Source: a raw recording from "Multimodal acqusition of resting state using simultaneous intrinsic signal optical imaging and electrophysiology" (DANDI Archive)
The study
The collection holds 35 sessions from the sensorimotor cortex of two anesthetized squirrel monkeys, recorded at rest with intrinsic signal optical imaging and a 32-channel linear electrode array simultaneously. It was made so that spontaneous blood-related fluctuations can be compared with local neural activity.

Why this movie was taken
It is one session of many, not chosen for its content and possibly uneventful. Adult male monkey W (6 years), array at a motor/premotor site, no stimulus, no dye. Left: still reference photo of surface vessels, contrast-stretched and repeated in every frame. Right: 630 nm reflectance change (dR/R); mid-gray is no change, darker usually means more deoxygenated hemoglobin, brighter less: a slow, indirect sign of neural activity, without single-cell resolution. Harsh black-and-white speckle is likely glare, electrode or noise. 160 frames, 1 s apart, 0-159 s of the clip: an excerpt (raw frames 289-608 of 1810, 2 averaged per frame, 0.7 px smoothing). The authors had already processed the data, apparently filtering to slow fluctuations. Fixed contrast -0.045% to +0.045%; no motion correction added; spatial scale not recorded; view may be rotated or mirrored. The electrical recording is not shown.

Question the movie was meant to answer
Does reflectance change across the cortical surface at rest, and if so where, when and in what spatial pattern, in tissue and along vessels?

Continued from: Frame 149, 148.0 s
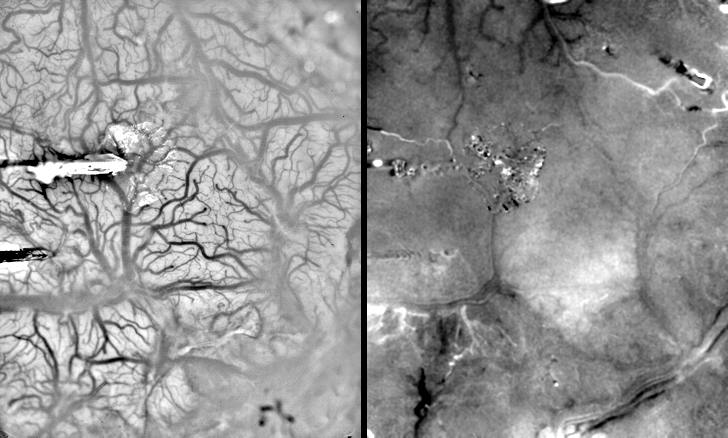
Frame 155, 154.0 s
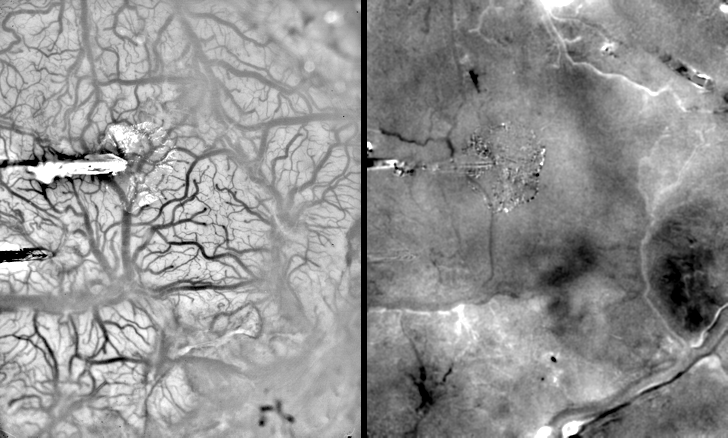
The far-side cortex falls into one of its deepest deficits as apparent constriction spreads down its artery. The upper vessel is strongly bright by 149 s; brightness enters the lower segment at 150 s and spans it by 151-152 s. The oval deoxygenates from its outer part at 149-150 s, then almost to that vessel by 153-154 s, with dark fine vessels inside. Supply loss fits, since the upper vessel is brightest near 151 s and the oval is darkest two to three seconds later, although a slow fade had begun earlier and tissue beside the upper vessel stays bright. At 150 s, a dark line runs alongside the bright lower segment, supporting the paired artery and vein proposed at 131 s.

Central cortex spends its surplus by 151 s, while the ascending branch is still dark, so that branch's constriction did not start the loss. Two deoxygenated foci then deepen and join by 154 s, as around 117 s, suggesting a recurrent, locally supplied territory. Below the trunk, tissue gains oxygenated blood meanwhile, and a small branch there darkens, perhaps dilating. Neural drive remains untested.

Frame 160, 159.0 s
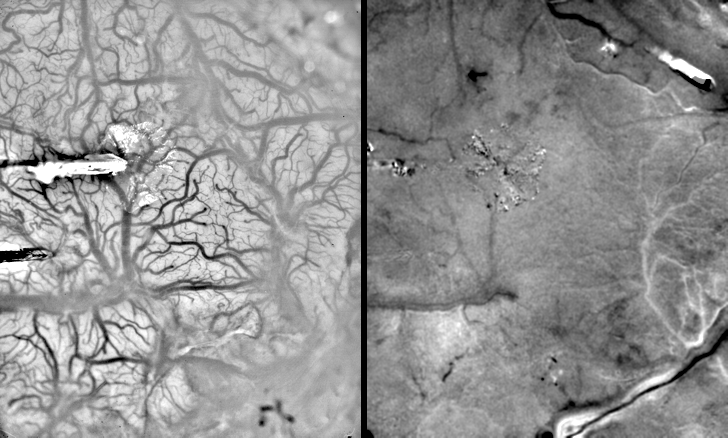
The far-side cortex regains oxygenated blood as its upper artery relaxes, while the lower segment still looks constricted. The oval's deep deficit shrinks from about 155-156 s and is nearly gone by 159 s, yet the lower winding vessel stays bright. Pale branches inside the oval, already faintly visible at 154 s, brighten too; this fits narrowed arterioles, though venules filling with oxygenated blood may contribute, and it qualifies the 154 s emphasis on dark vessels. The upper vessel has been losing its brightness since about 151-152 s, and its far part is itself a thin dark line from 155-156 s, tapering toward the bend: dilation probably entering at that end, as at 77 s. Its relaxation thus begins before the oval turns, so it could supply the recovery, with deeper feeders or lower oxygen use still possible.

The central foci dissolve by 158 s, leaving a milder deficit nearer the corner vessel. The trunk turns dark by 156 s as the surplus below it ebbs, resembling arterial dilation. This coincides with abrupt changes along large vessels at both corners, so a pressure change or slight brain movement may contribute. Throughout the clip, local vasomotion remains plausible; neural drive is untested.

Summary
The cortex draws oxygen from arteries and penetrating arterioles, and veins carry off the blood left over. At 630 nm, tissue darkens as deoxyhemoglobin accumulates; a surface artery can darken when it dilates and brighten when it narrows. With no stimulus, this balance never settled. The far-side oval swung from surplus (0 s) through deficits near 8, 24, 37 (shallow), 50, 64, 94, 107, 123 and 153–154 s, with recoveries between. The upper vessel beside it mirrored these swings as a dilating and constricting artery would; lower down, a vein probably runs alongside. The trunk darkened from about 83 s and its ascending branch followed by 87–95 s; both later paled in the same order. Cortex below the trunk gained oxygenated blood at 86–87 s and lost it by 99 s and again by 141 s. Central cortex brightened at 94–95 and 146–148 s, and formed dark foci near 118 and 154 s. Local vasomotion is the most economical reading, but vessel calibre and neural activity were not measured here.

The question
Yes: reflectance changes at rest, and the movie answers where, when and in what pattern clearly for this clip, but the cause only partly. Tissue changes in patches, often bounded by vessels; the oval's troughs are 13–16 s apart until 64 s and 13–31 s apart afterwards, within a signal already limited to about 0.01–0.1 Hz. Vessels form sharp branching lines that may match or oppose nearby tissue. At 0 s the oval is bright beside a dark vessel; at 95 s it is dark while central cortex is bright. At 131 s the arteries above the array are bright while the far-side vessel is dark, so arterial trees differ from each other. The movie cannot say whether they also share a systemic swing, because the average over the field stays at neutral in every frame: opposite patches are then partly unavoidable, as when a global signal is removed from brain imaging [PMC3709423]. Edges along the large corner vessel may include movement, and the straight dark band above the array at 116–123 s is probably a shadow or fluid.

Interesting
1. Apparent arterial tone spreads along branches in some episodes: the far-side vessel at 77–79 s, and trunk to ascending branch at 83–95 s. This could be conduction through endothelium and smooth muscle; in mice, conducted dilation travels about 4 mm/s along cortical arteries [PMC12337775], so delays of several seconds would be slow unless the path is long. Low to moderate confidence: over the whole clip the average delay along either vessel is under about one second, and at 146–148 s the junction darkened first. Test: two-photon diameter and flow measurements along the same vessels, with a known scale.

2. The oval and its upper artery are mirror images with no average lag (correlation about −0.7), and their turning points usually fall within 3 s of each other, either one first. This fits supply set by that artery, but tissue supplied by it alone should lag, and the oval sometimes recovered without it (97–99 s). Central cortex brightened before its visible arteries darkened at 143–147 s. Moderate confidence in the timing, low in the cause; in another clip of the same animal the pairing was weak or absent. Test: multiwavelength imaging with laser speckle flow, on unfiltered data.

3. Many territories switch almost together (115–117 and 144–146 s). A shared pressure, breathing or arousal change may act on unequal local tone, or blood may be redistributed between arterial trees. Low confidence, since opposite signs are partly built into the map and movement may contribute. Test: data before any common signal is removed, motion correction, blood pressure and respiration records, and alignment with the array's local field potentials and spiking.

